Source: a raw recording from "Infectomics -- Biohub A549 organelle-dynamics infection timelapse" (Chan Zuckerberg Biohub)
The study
Live human lung adenocarcinoma A549 cells carrying fluorescent reporters are imaged over time on Mantis, a combined label-free and light-sheet microscope, uninfected or after adding dengue or Zika virus (each at MOI 5), with 81 fields per condition.

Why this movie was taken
It is one field of dengue well B3, in a collection made to compare cells across the three conditions; it was not chosen for what it shows and may be uneventful. Left: fluorescence, green = CAAX-mScarlet (plasma membrane), magenta = H2B-IFP (nucleus). Right: label-free phase of the same field, one plane. There are 11 frames, 120 min apart, from 5 h to 25 h after infection (taking the archive's 'hours post perturbation' as the first frame); 0.260 µm per pixel. Fluorescence is a projection that may not span the cells' whole depth, reduced in size, at gamma 0.7 with fixed contrast; the brightest parts can saturate. Bleaching, drift and focus were not corrected. No channel reports which cells are infected. Fields of one well can overlap, so they are not independent replicates; the uninfected control is another well (B2).

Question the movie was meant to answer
Do the shape, membrane, nuclei, number or arrangement of cells in a dengue-exposed well change between 5 h and 25 h, and if so, how and when?

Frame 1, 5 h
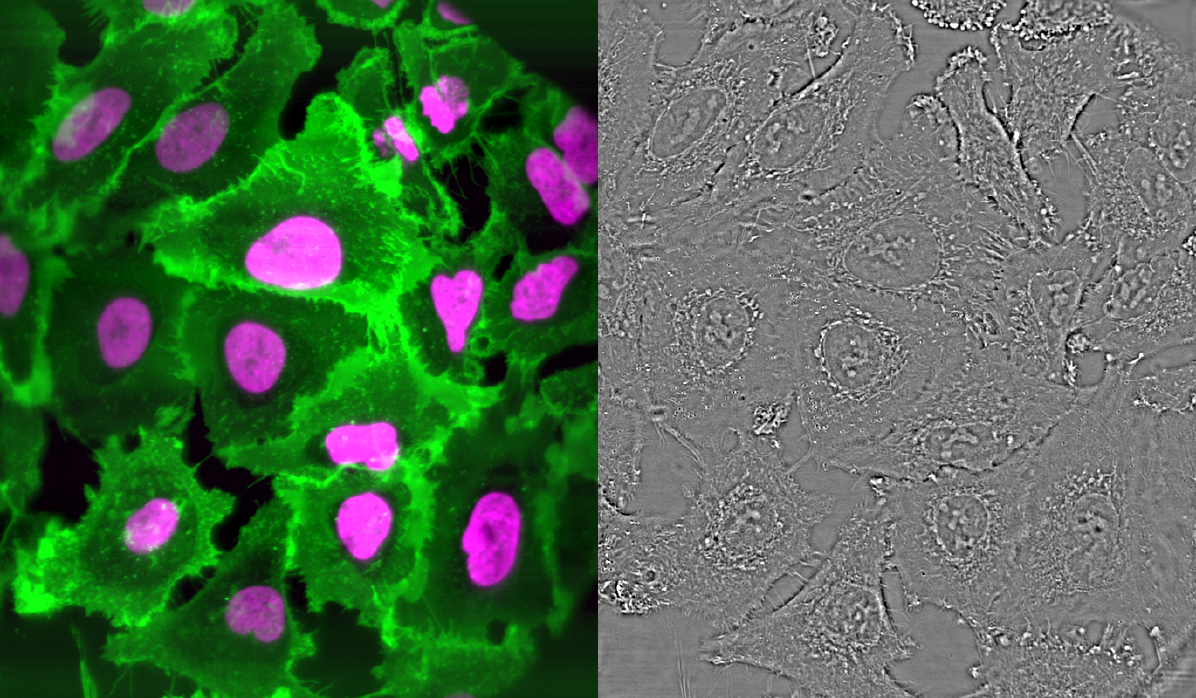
These A549 cells, a line derived from lung adenocarcinoma, form a loose epithelial sheet, gripping the substrate and one another while their actin cortex shapes the surface. CAAX-mScarlet, lipid-anchored to the inner face of the plasma membrane, outlines that surface, and H2B-IFP marks chromatin. Phase adds unlabelled structure: nucleoli, and granules around the nuclei that are probably mitochondria, lipid droplets and lysosomes.

Dengue virus is known to enter by endocytosis, and its RNA is translated and copied on remodelled ER membranes. At 5 h, cells that took it up would probably be in early translation and replication, before most progeny are released. The experiment asks whether that hidden work later alters adhesion, shape, nuclei or survival; no reporter shows which cells are infected.

For now most cells look healthy and adherent: they are flat, with broad cytoplasm, intact nuclei and distinct nucleoli. Fine membrane spikes fringe many borders, probably filopodia and retraction fibres, and cells overlap or touch around small bare gaps. Near the upper gap two small nuclei, each a dense bar with a dimmer lobe, face each other in separate narrow cells; they are probably sisters just leaving mitosis. Other nuclei are indented and one is heart-shaped, which is common in cancer lines and so a baseline. Granular, rounded material already lies along the top edge, too early to be read as late dengue damage.

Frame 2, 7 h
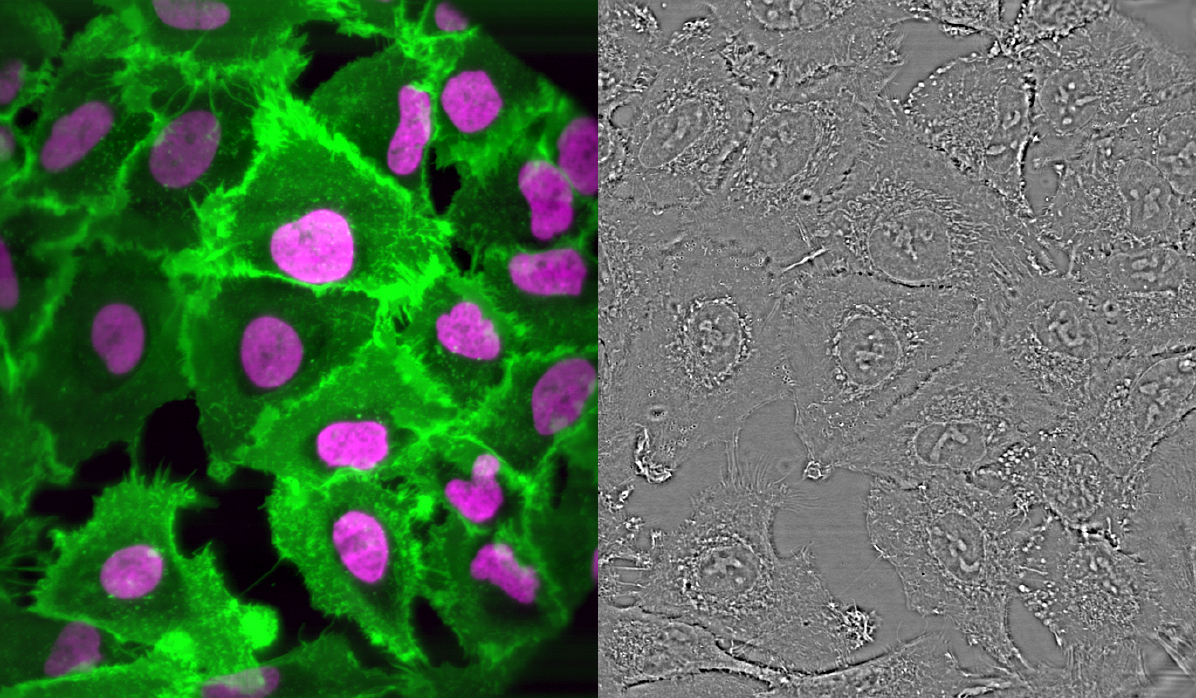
The sheet is still dividing and rearranging, without a general loss of adhesion. Where one large nucleus lay at the lower right, two smaller, lobed nuclei now sit in compact, granular cells. The large cell probably divided between frames: chromatin re-forming after mitosis often gives small, folded nuclei, and the two together hold nearly as much H2B as the one did. Mitosis itself was not captured, and migrating neighbours could also explain the pair.

The upper-gap sisters are returning to interphase. Their clumped nuclei are now larger, about 190 µm² each, smooth and matched in H2B content, and the narrow cell bodies around them have spread, as expected of daughters re-expanding their nuclei and re-adhering.

Lower down, cells have pulled apart and the small gaps have merged into wide bare substrate. The lower-left cell has moved down, leaving a fan of probable retraction fibres, while its former neighbour seems to have moved toward the lower edge. CAAX-rich knobs without H2B at the moving cell's margin are probably ruffled or retracting membrane. Ordinary migration suffices to explain this; dengue cannot be credited without the control.

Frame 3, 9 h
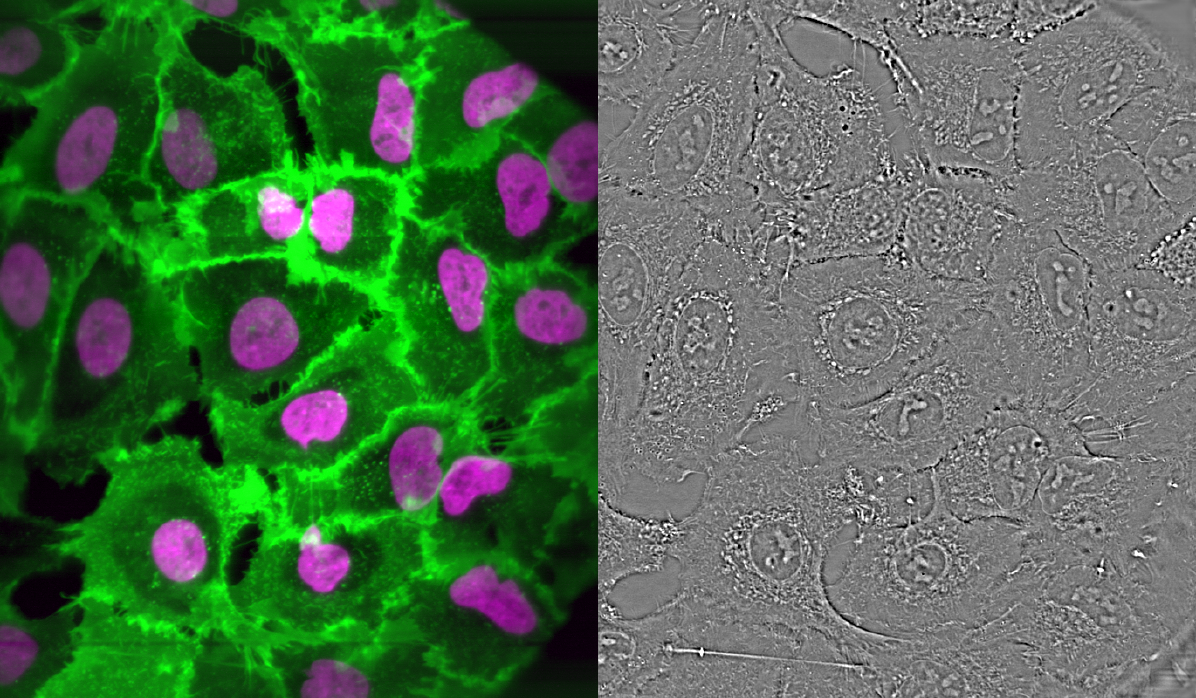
The brightest central cell has divided: its single large nucleus is replaced by two small, bright ones, nearly touching, with a membrane boundary between them. The loss of the mother at that spot makes this a firmer lineage than the earlier candidate. In under two hours the cell must have rounded, segregated its chromosomes and cleaved, none of which was caught. The daughters are still compact and granular in phase, but already re-adhering, with chromatin probably still decondensing. The strong membrane signal where they meet probably reflects folded, overlapping membrane at the new contact, perhaps with a midbody remnant.

Below, cells have migrated and spread back over much of the bare substrate, so the earlier separation was reversible and not the start of detachment. The lower-right post-mitotic pair has moved little, while a dimmer cell has pushed in beside it.

Two bright neighbours in the lower group, side by side since 5 h, have moved apart and reveal a faint H2B thread stretched between their nuclei. The upper nucleus is drawn to a point and the lower one carries a small lobe, both facing the thread. This is probably a chromatin bridge left from a division before the movie, with its pull deforming both nuclei.

Cycling and adhesion continue, but infection of these cells is unknown.

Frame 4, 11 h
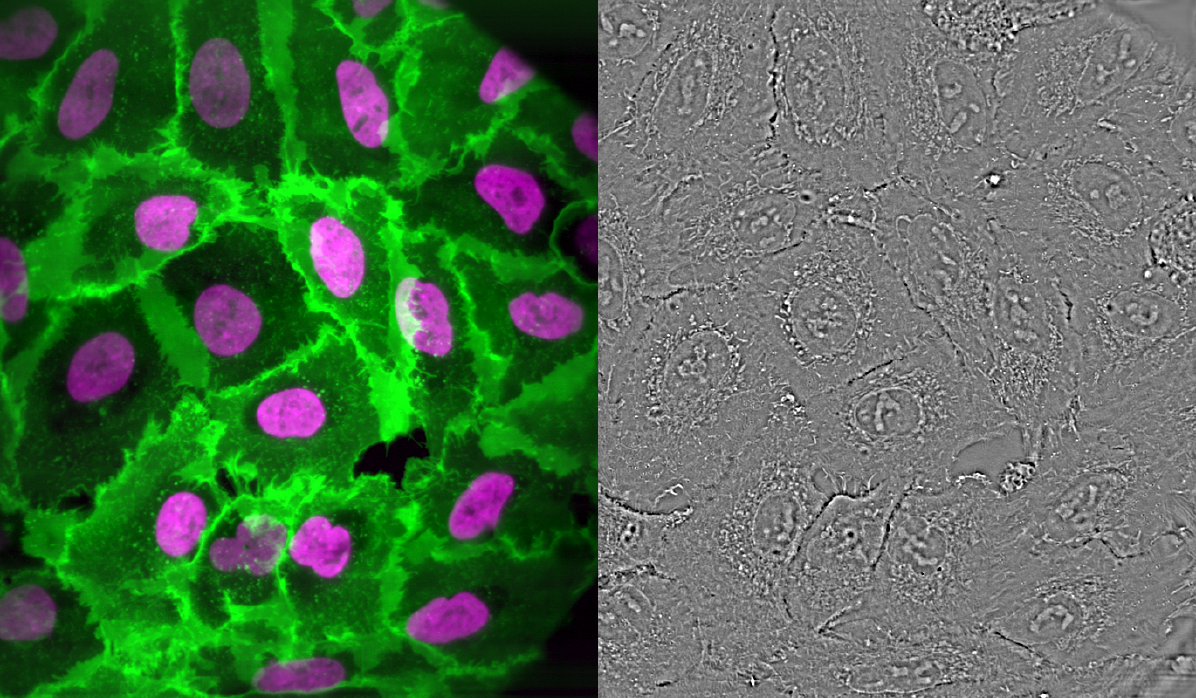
The two daughters have flattened and rejoined the sheet, but their chromatin has not fully separated. Their nuclei, side by side at 9 h, now lie on either side of the dimmer large nucleus below, larger and smoother as chromatin decondenses. A thin H2B-positive thread about 27 µm long still runs from one to the other, a chromatin bridge. In other cells such bridges arise from fused chromosomes or unresolved linkage and can delay cytokinesis (PMC10131833); the cause here is unknown. The daughters have probably crawled apart on actin-driven lamellae, drawing it out. The fainter thread in the lower group is no longer visible, and may have broken.

The sheet has closed most of its bare substrate, including the upper gap, over which its neighbour advanced. The broad, even bands of CAAX signal between cells probably mark overlapping lamellae, two membranes summed in the projection, so contacts here are loose.

In the lower group, a dim, lobed nucleus now sits between two brighter ones, probably a cell that migrated from the right. A new small gap has opened near its likely starting place. The compact granular body beside that gap shows no clear H2B signal; it could be a retracting edge or a cell fragment, not proof of death. General cytopathic change is still absent.

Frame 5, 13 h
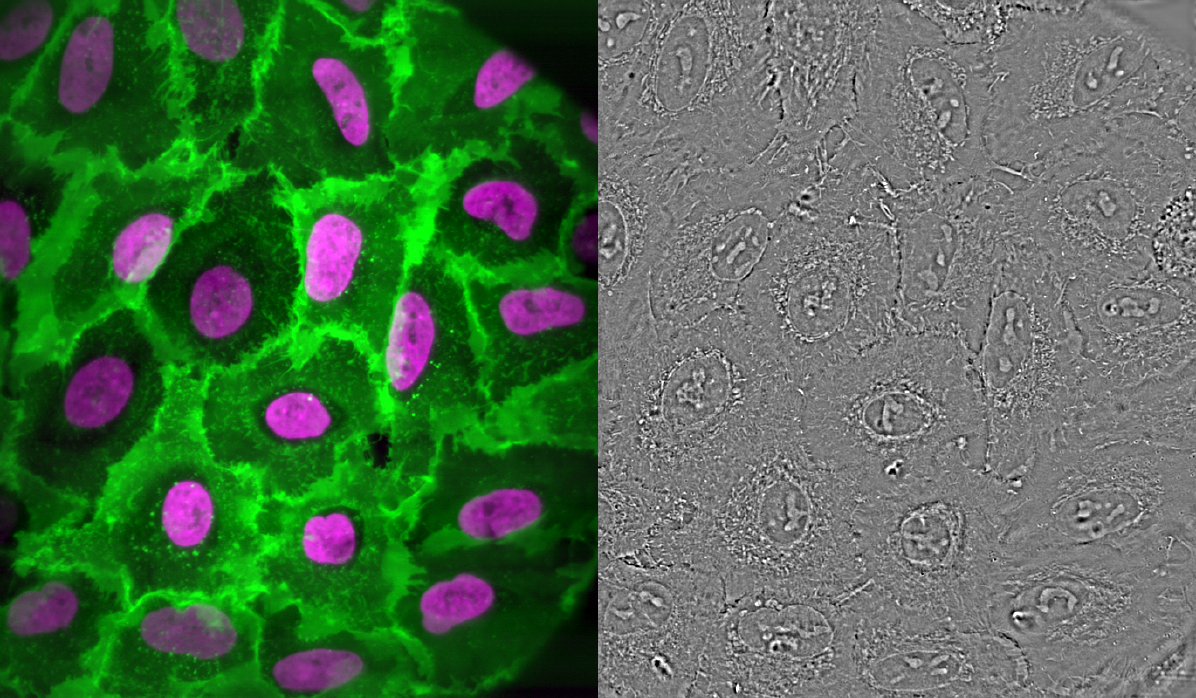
The sheet keeps sealing itself while cells change places inside it. Around the new gap, neighbouring lamellae have advanced until only a slit of bare substrate remains. The compact granular body beside the gap is gone, with no nearby nucleus clearly lost; this favours a transient retracted edge over a dying cell, though a fragment could have washed away.

In the lower group, the dim cell appears to have slid out from between its two brighter neighbours and spread below them. Its lobed nucleus is now a broad, smoother oval, so the lobing was probably mechanical squeezing by neighbours, not fragmentation. Elsewhere, overlap bands have narrowed or shifted and the nucleus beside the right-hand daughter has elongated, probably because lamellae slide over one another and cells reorient under changing tension.

The daughters of the 7–9 h division have moved a little further apart, and their chromatin bridge shows only as two H2B stubs pointing at each other. Its middle may be broken, too thin, or outside the projected depth.

No new division is evident. Small CAAX puncta near some nuclei are probably endosomal membrane and do not identify infection. Dengue replication may be under way, but adhesion and motility remain intact.

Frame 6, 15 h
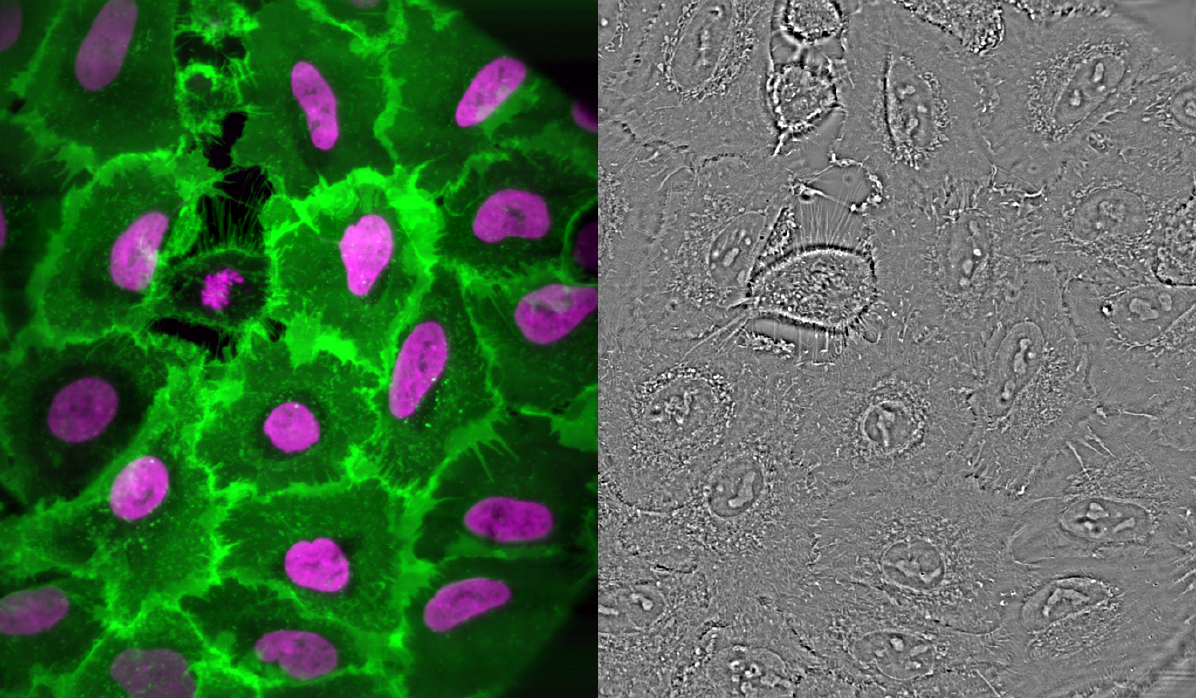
A cell near the centre has been caught in mitosis, the stage missed in every earlier division. At 13 h it was flat with a smooth, dim nucleus. Now its chromatin is condensed into a compact plate-like cluster with projecting arms, probably prometaphase or early metaphase, and nucleoli and nuclear outline have vanished from phase, as expected once the nuclear envelope breaks down. A tiny H2B speck lies apart from the cluster, possibly an unaligned chromosome or fragment. Cortical actomyosin tension has probably drawn the margin in, baring substrate above and below. The cell stays tethered by retraction fibres, which in other cells guide spindle orientation and re-spreading.

The mitotic cell sits between the two daughters of the 7–9 h division, and their chromatin bridge arches past it, traceable from nucleus to nucleus over about 50 µm. It was therefore not broken at 13 h.

At the top edge, another cell's flat nucleus is gone, replaced by two compact bodies, each holding a faint H2B clump. They are probably newly divided daughters whose chromatin lies mostly outside the projected depth.

Elsewhere neighbours have sealed the slit-like gap, so the new openings look local rather than general cytopathic detachment. Dengue, if present in the mitotic cell, has not prevented mitotic entry; whether it completes division is still unknown.

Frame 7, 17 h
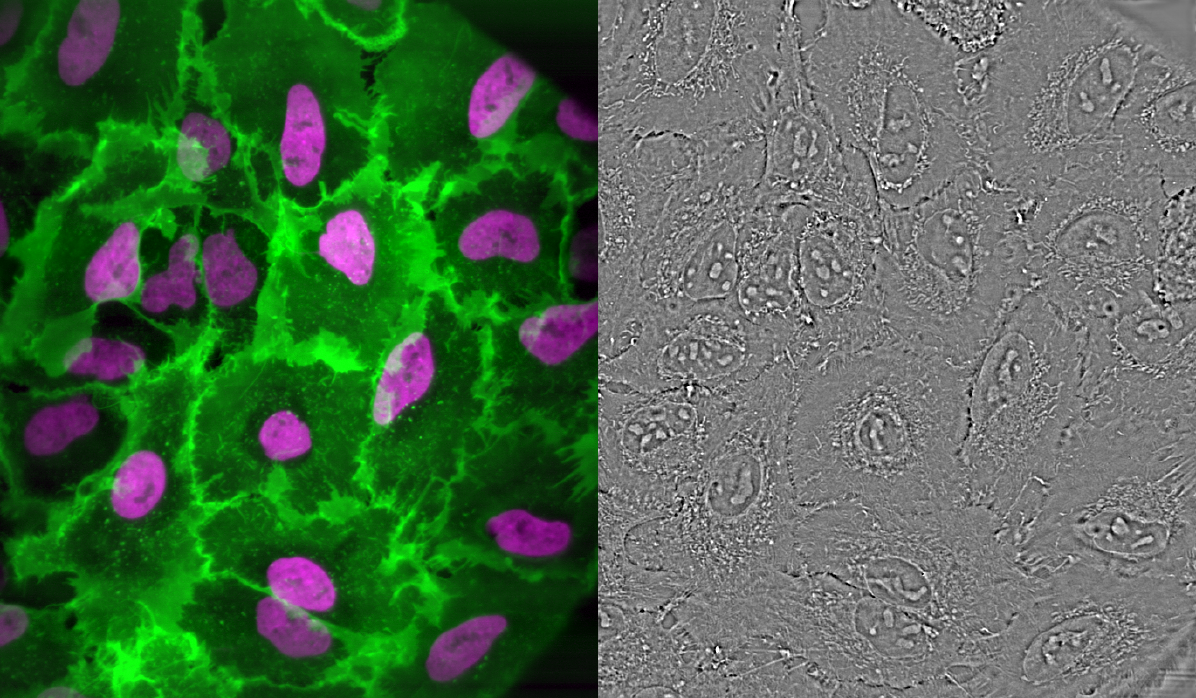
The mitotic cell has left mitosis, and the sheet has closed around its progeny. Its condensed chromosomes are gone. Where it and the two compact bodies above had been, four dim, decondensed nuclei now lie: a side-by-side pair, one to their lower left and one farther up. Their similar H2B content fits the products of two divisions. Who belongs to whom is uncertain: the pair could be sisters, or cells from the two divisions could have mingled.

The new nuclei show several nucleoli in phase, as expected when rRNA transcription resumes in early G1. A membrane line already separates the pair. One of them is deeply lobed, perhaps from uneven envelope reassembly or squeezing, and each has a small H2B body at its margin: between the nuclei beside the lobed one, and on the far side of its partner. These are probably micronuclei from missegregated chromatin, or nuclear buds.

The bridge between the older daughters is now two stubs with no thread traceable between them, so it has probably snapped as the new cells spread through, though thinning or a change of depth is possible. Lamellae have re-spread over nearly all the bare substrate, and in the lower group two cells have brought their nuclei together. Dengue exposure has not visibly stopped division or re-adhesion here, though infection of these cells remains unknown.

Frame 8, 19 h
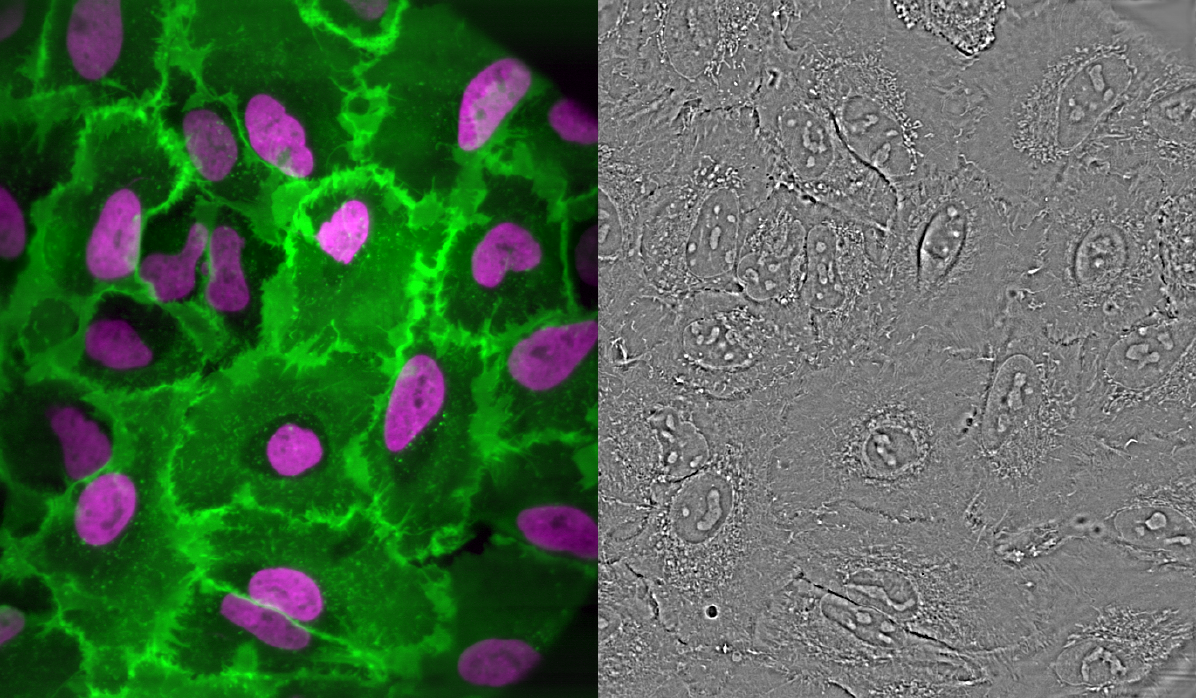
The sheet remains intact but crowded, and cells are pressing their nuclei into new shapes. The tall nucleus above the right-hand daughter of the 7–9 h division has slid toward its dimmer neighbour, tilted and become scalloped. In the lower group, the two nuclei still lie either side of a sharp membrane line, the lower one now flattened along it, which suggests the cells abut more than they overlap.

The post-mitotic pair is different. One nucleus is still deeply lobed and its partner is now waisted, with both small H2B bodies still at their margins. Persistent lobing weakens slow envelope reassembly as the explanation, and squeezing remains possible. Two bodies lasting two hours fit micronuclei better than passing folds, though a narrow link to the nuclei cannot be excluded; such errors are common in cancer lines.

The right-hand daughter's nucleus is more compact and notched, about 165 µm² against 210 µm² at 17 h, with a strong phase edge and visible nucleoli. The cell may have thickened, or the chromatin stub that still leaves the nucleus toward its sister may pull on it; it is not clearly pyknotic. The sister keeps a bent stub. A small gap has opened at lower right. No new division or clear death appears, so dengue-specific damage is still not evident.

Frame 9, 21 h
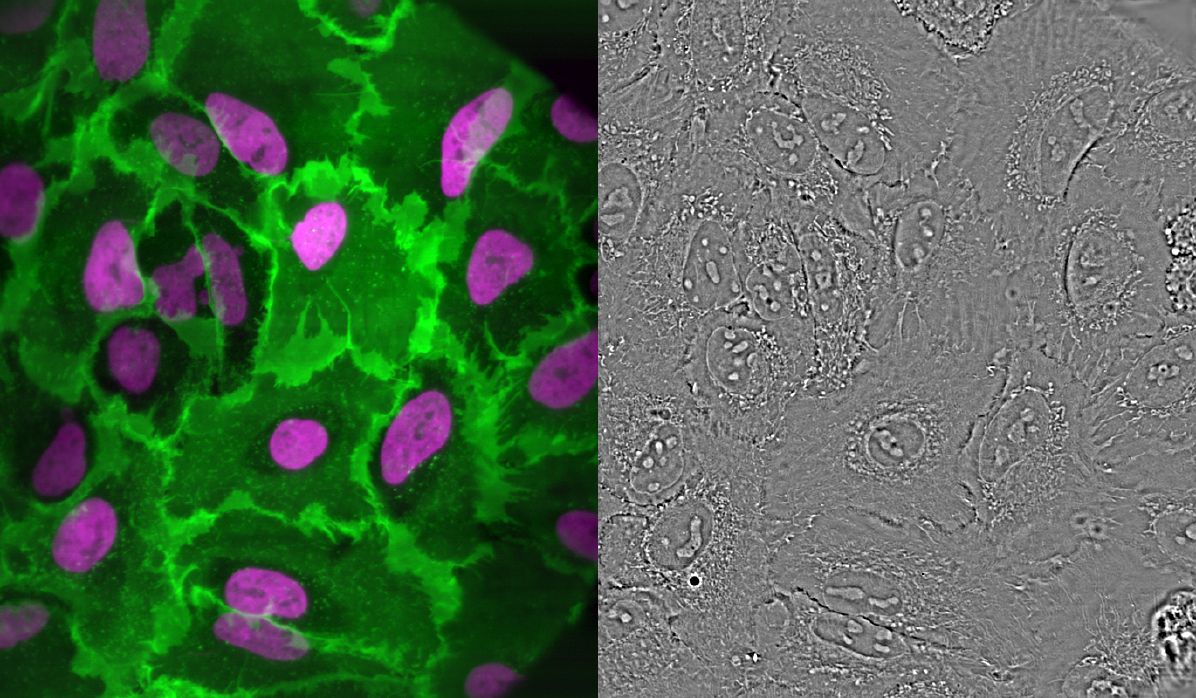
The sheet is now at its most closed, and some of the nuclei bent at 19 h have recovered. The right-hand daughter's nucleus has lost its deep notch and strong phase edge and looks broader, so its compaction was reversible and probably mechanical, not pyknosis. The scalloped nucleus above it is again a smooth oval. The H2B stub still leaves the daughter's nucleus and ends short of its sister, which keeps only a short one, fitting a broken bridge.

Between this daughter and the bright cell below, an unrelated neighbour present since 5 h, a lamellar overlap has been drawn into concave arcs ending in thin CAAX-rich strands. One margin is probably retracting while its older adhesions hold. The lower-right gap has closed, as lamellae still advance elsewhere.

The post-mitotic pair remains deformed: one nucleus is lobed, the other pressed into a tall rod along the membrane between them. Both H2B bodies persist, and the one between the nuclei is now round and visibly separate, strengthening the micronucleus reading.

A compact granular body has appeared at the lower-right edge, without clear H2B signal where fluorescence fades; it could be mitotic or dying. No general cytopathic change is visible.

